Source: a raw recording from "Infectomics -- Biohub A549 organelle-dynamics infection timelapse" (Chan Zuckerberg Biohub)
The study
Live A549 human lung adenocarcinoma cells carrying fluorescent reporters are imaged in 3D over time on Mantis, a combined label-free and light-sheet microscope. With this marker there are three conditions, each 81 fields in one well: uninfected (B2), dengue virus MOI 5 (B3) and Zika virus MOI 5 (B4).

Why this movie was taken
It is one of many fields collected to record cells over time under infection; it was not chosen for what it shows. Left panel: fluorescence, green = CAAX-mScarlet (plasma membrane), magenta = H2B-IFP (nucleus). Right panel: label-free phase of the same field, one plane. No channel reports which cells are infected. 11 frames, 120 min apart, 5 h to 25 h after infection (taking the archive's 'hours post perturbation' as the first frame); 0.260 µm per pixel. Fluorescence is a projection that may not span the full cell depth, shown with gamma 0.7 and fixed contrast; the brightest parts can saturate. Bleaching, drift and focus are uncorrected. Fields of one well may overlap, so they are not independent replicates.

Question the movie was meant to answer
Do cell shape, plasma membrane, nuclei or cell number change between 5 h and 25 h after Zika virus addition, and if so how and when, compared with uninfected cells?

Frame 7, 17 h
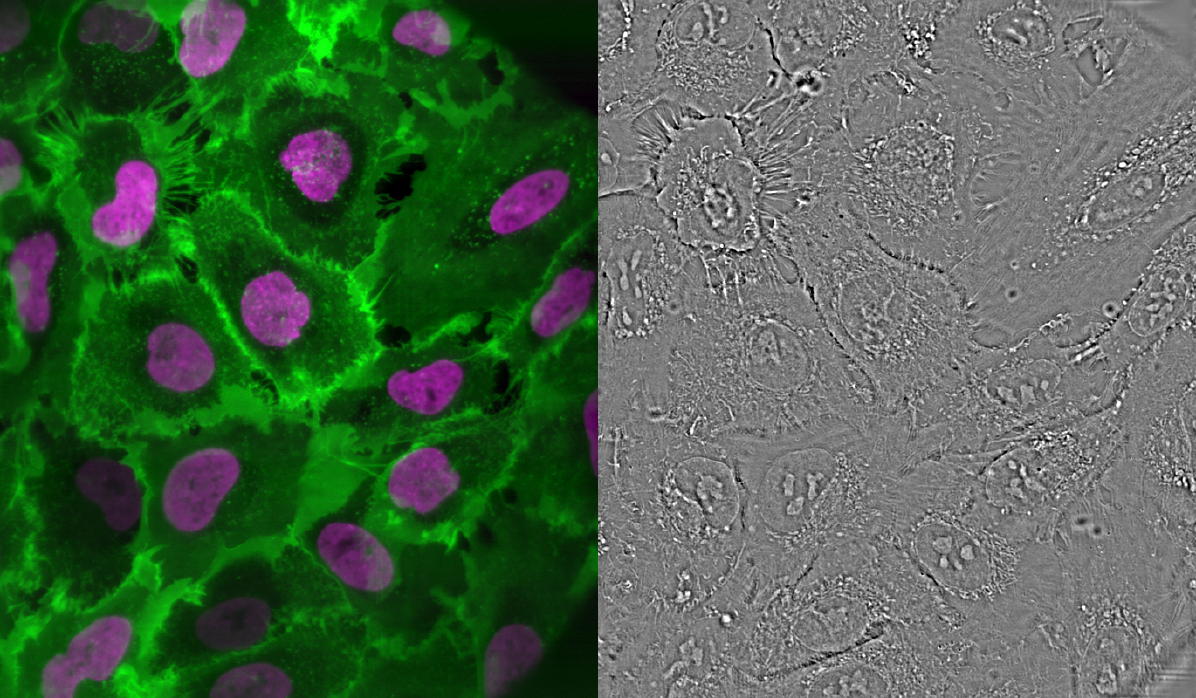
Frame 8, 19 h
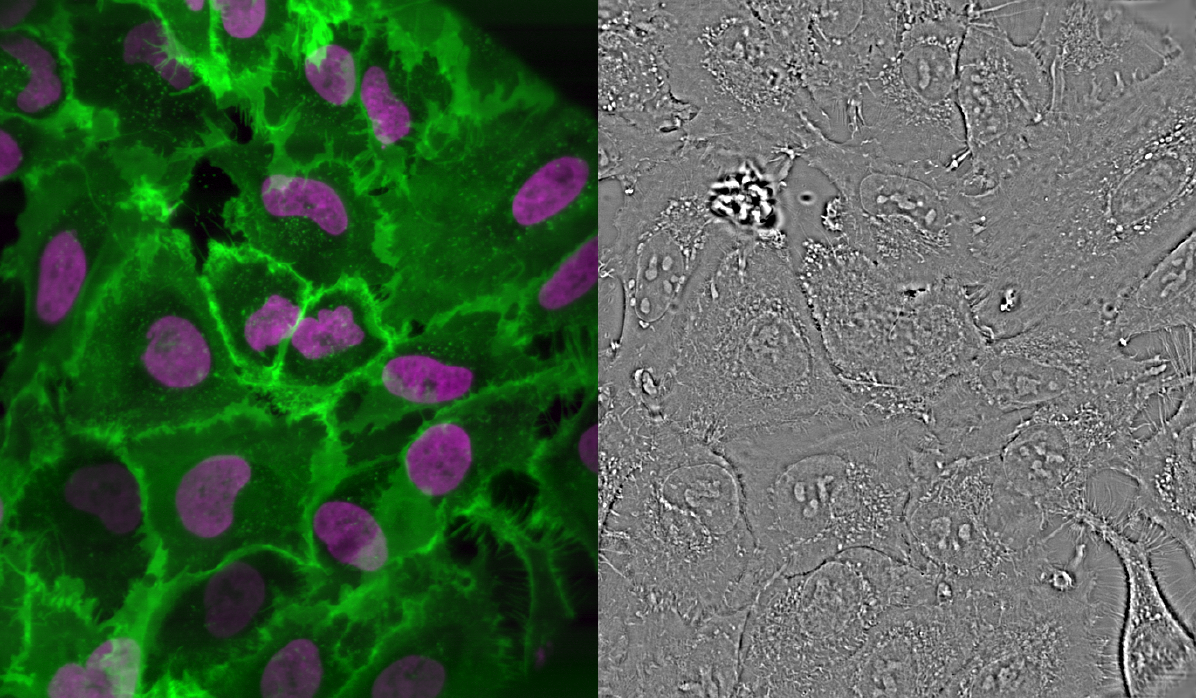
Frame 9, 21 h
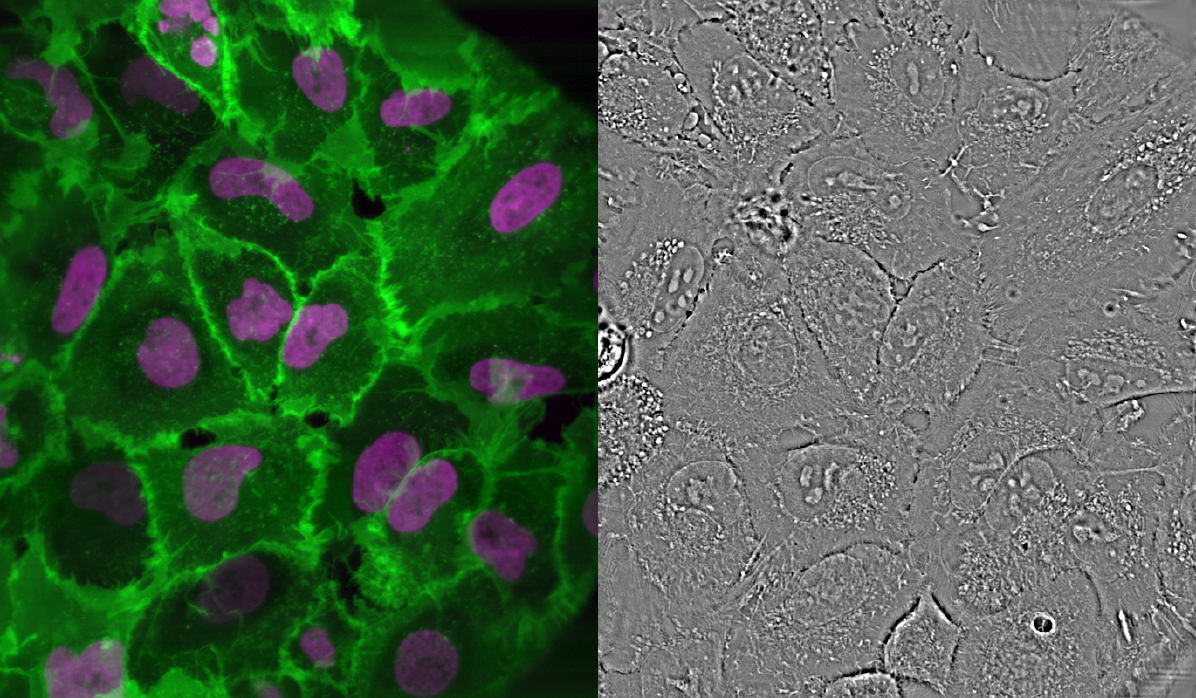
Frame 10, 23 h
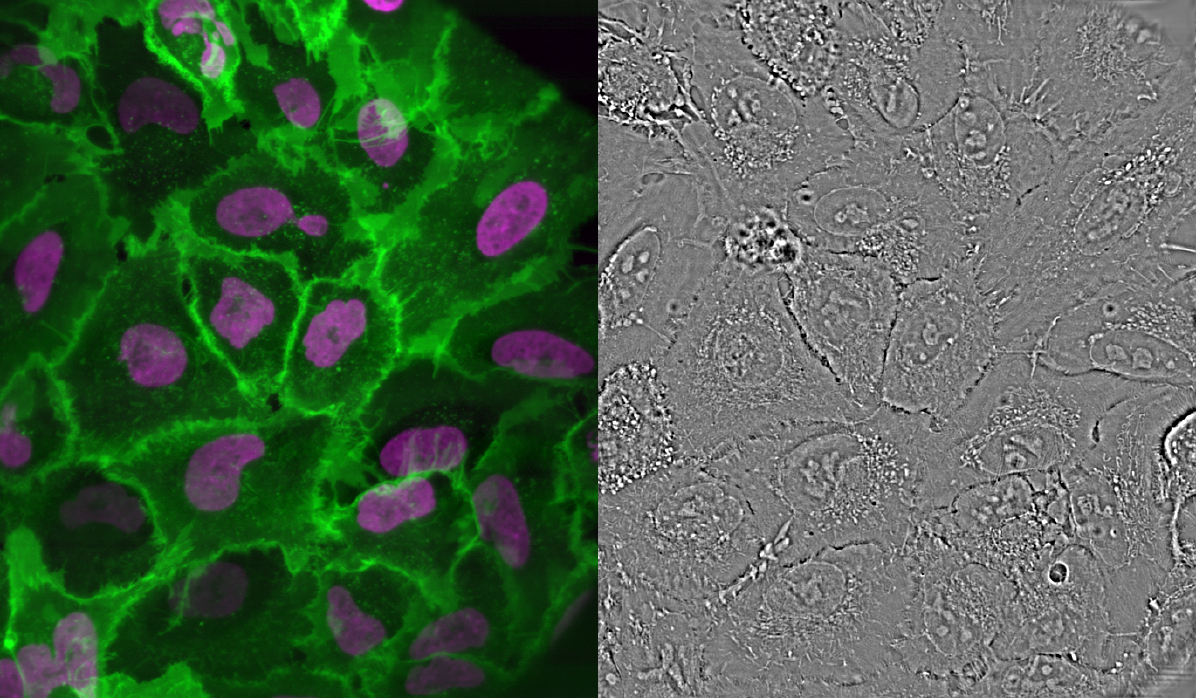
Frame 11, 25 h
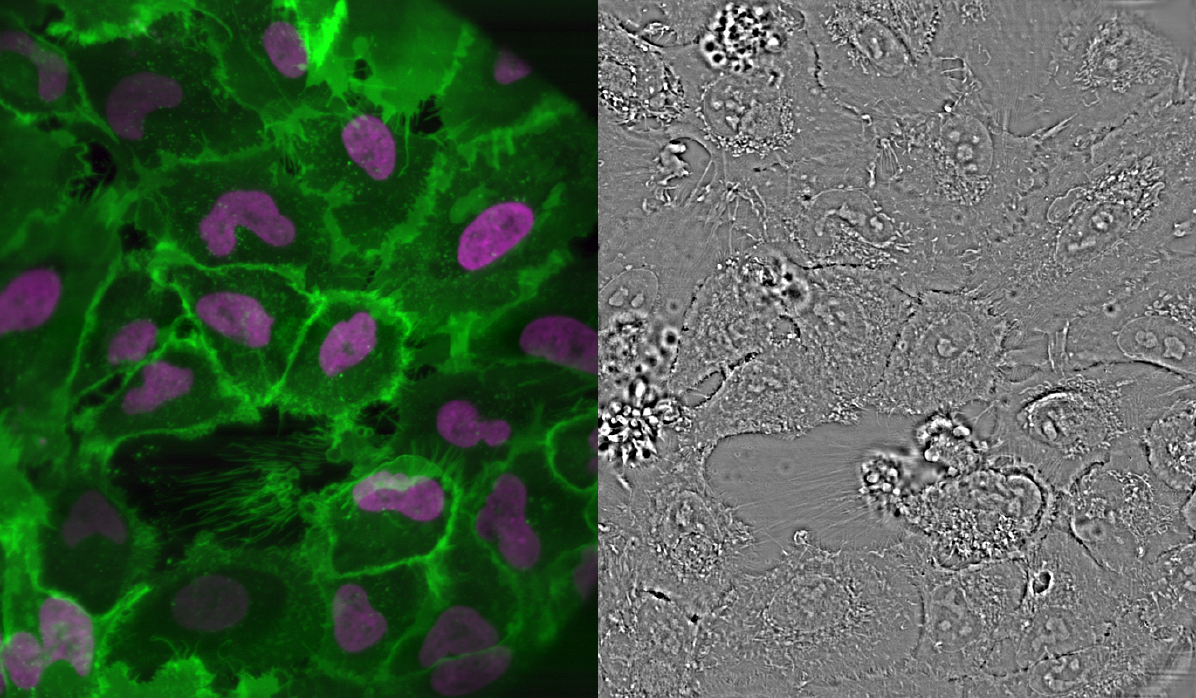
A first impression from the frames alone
One nucleus goes from banana to oval with a necked lobe to horseshoe within four hours, without dividing. Seen: the nucleus is bent at 19 h, longer and curved at 21 h, a smooth oval with a small lobe on a thin neck at 23 h, and a horseshoe at 25 h with the lobe no longer distinct. The notes found total H2B nearly unchanged from 21 to 23 h. The cell shifted toward the gap beside the dead cell as this happened. Inference: the nucleus may be unusually soft and deformed as the cell fills the gap, or pushed by a cytoplasmic mass such as a viroplasm or centrosomal organelle cluster. Reabsorption of a herniating lobe would imply a reversible bleb, with possible envelope rupture at the neck. A thin neck turning into view is an alternative.

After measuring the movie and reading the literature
One nucleus bends, pinches, then becomes a horseshoe
In one cell of a Zika-exposed culture, a single nucleus went from banana to two unequal parts joined by a thin bridge to horseshoe in about four hours without dividing; the pinched-off part looked like a whole nuclear lobe, and what bent it, and whether that cell was infected, are unknown.

The tests that would name a cause cannot be run here: there is no z-stack and no viral, centrosome or rupture marker. The one causal test that could be run went against a general rule. Signs of an organelle mass in the bend (both phase granules and membrane puncta) were found in only 7 of 42 measurements of other bent Zika nuclei and 1 of 16 uninfected ones.

What is seen is one nucleus in one cell. It is a banana at 19 h, longer and bent at 21 h, an oval joined by a thin bridge to a small lobe at 23 h, and a horseshoe at 25 h. Fluorescence and phase outlines agree, projected area stays between 242 and 283 µm², nothing is saturated, and H2B falls no faster than in neighbouring nuclei. The last step is the fourth-largest shape change of 551 tracked transitions. The projection could exaggerate how thin the bridge is; it is unlikely to have made the whole sequence. With frames two hours apart, nothing is known of the steps between.

The suggested bleb is not supported. The lobe holds about a sixth of the H2B at the body's density, and a nucleolus sits in that end of the nucleus in all four frames. The simplest reading is that the middle of the nucleus narrowed and widened again. Rupture is untested.

In this nucleus, granular cytoplasm fills the hollow side in 4 of 4 frames and lies over the bridge at 23 h. It may shape the nucleus or merely fill a hollow. Gap filling fits the shift of about 12 µm between 19 and 21 h, but the gap had closed before the largest changes.

Whether virus matters is open. This nucleus was notched at 5 h, and two uninfected nuclei also lobe or unbend within hours. Against that, strongly non-convex single nuclei at 19-25 h number 26 of 160 in three Zika fields and 0 of 153 in three uninfected fields; early they were 6 of 128 and 8 of 126. These are repeated looks at fewer cells, in one well each, with unblinded exclusions.

The record has no paper and no statement on nuclear shape. The nearest paper opened, PMC13288479, shows Zika vesicles gathered on one side of A549 nuclei by 24 h but, in the passages read, no nuclear bending. Cytomegalovirus is known for a kidney-shaped nucleus around its assembly compartment (abstract). What remains new is a single live example of reversible whole-nucleus necking, of unknown cause. A 3D film with viral and centrosome markers in replicate wells would decide it.

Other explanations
1. Ordinary A549 nuclear plasticity unrelated to virus (about 0.45 as sufficient cause; compatible with an organelle mass). For: 2 uninfected nuclei in one field changed strongly (bilobed 9-15 h, compact and folded 17-19 h, bilobed by 25 h; C-shape with a tail at 13 h, oval at 17 h); early uninfected fields had 8 of 126 single nuclei below 0.91 against 6 of 128 in Zika fields; the focal nucleus was notched at 5 h. Against: late counts 26 of 160 Zika (22 of 156 without the focal nucleus) vs 0 of 153 uninfected. These are nucleus-frames, repeated over time, one well per condition.
2. Rotation or limited projection depth: 0.15 for exaggerating the neck, under 0.05 for the whole sequence. For: the projection may omit part of the nucleus. Against: stable area, agreeing phase outlines; the phase plane does not resolve the bridge under the granules.
3. Reabsorbed herniating bleb: under 0.05. Lobe has body-level H2B, a nucleolus and 30-43 µm²; blebs are reported with reduced DNA or H2B density (PMC11883270, PMC13060922, abstracts only). Rupture not testable.
4. Micronucleus or neighbour: under 0.03. H2B bridge, one cell outline, end continuous at 21 and 25 h.
5. Gap filling beside the dead cell: 0.15 as contributor. The nucleus moved about 12 µm between 19 and 21 h, mostly towards the gap, but the gap was closed by 21 h, before the largest changes. Stage drift was not subtracted.
6. Amitotic splitting or apoptosis: under 0.03. Broadly rejoined at 25 h, no condensation, cell spread.

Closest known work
Nearest opened: PMC13288479 (passages read). Zika and West Nile replication vesicles cluster on one side of the nucleus at the MTOC in A549 cells, in about 80% of Zika-infected cells by 24 hpi at MOI 1; a microtubule cage encloses vesicles and nucleus (imaged for West Nile). Same: cell line, virus, timing, one-sided mass. Differs: fixed, virus-stained cells; no nuclear bending or necking in the passages read. What is left as new: one live example of reversible whole-nucleus necking in a Zika-exposed culture, cause untested.
PMC10754076 (passages read): live Zika ER compartments converging beside the nucleus; no nuclear-shape result in the passages read.
PMC13761373 (passages read): nuclear blebs followed live, about half reabsorbed in interphase; small MEF/HT1080 blebs, not a nucleolus-bearing lobe.
PMC11891074 (passages read): review citing Cortese et al. 2017 on Zika cytoskeletal cages; Cortese itself not opened.
PMC8435300 (passages read): Zika viral factories by EM in glioblastoma cells; no nuclear-shape result in the passages read.
PMC3447744 (abstract only): cytomegalovirus, kidney-shaped nucleus wrapping around a juxtanuclear assembly compartment. Same geometry, different virus.
PMC3206950 (abstract only): nuclear budding on a thin chromatin stalk; ours stayed attached.
PMC9376816 (abstract only): nuclei deform around obstacles without rupture; external posts.
PMC10766649 and PMC13517270: opened for nuclear-shape terms; nothing relevant.

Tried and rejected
Reversible bleb: rejected on density, size and nucleolus. Chromatin loss: decline in line with the field. Organelle mass as a general cause of bent nuclei: came out against (7 of 42 Zika, 1 of 16 uninfected with both signals).
Late low convexity in Zika fields: survives exclusion of merged, mitotic and telophase objects (14 of 61, 5 of 55, 7 of 44 vs 0 of 47, 0 of 59, 0 of 47), but exclusions were by eye and unblinded, and the lower quartiles then narrow: 0.925, 0.927, 0.947 vs 0.951, 0.969, 0.967, against 0.912, 0.923, 0.907 vs 0.946, 0.960, 0.967 before exclusion. The early difference seen before exclusion (uninfected less convex) mostly vanishes after it.
Shape-change rate: late median IoU 0.867, 0.857, 0.863 (Zika) vs 0.868, 0.898, 0.918; one control overlaps. Dengue not opened (limit of five movies). 3D, infection and rupture tests not possible.

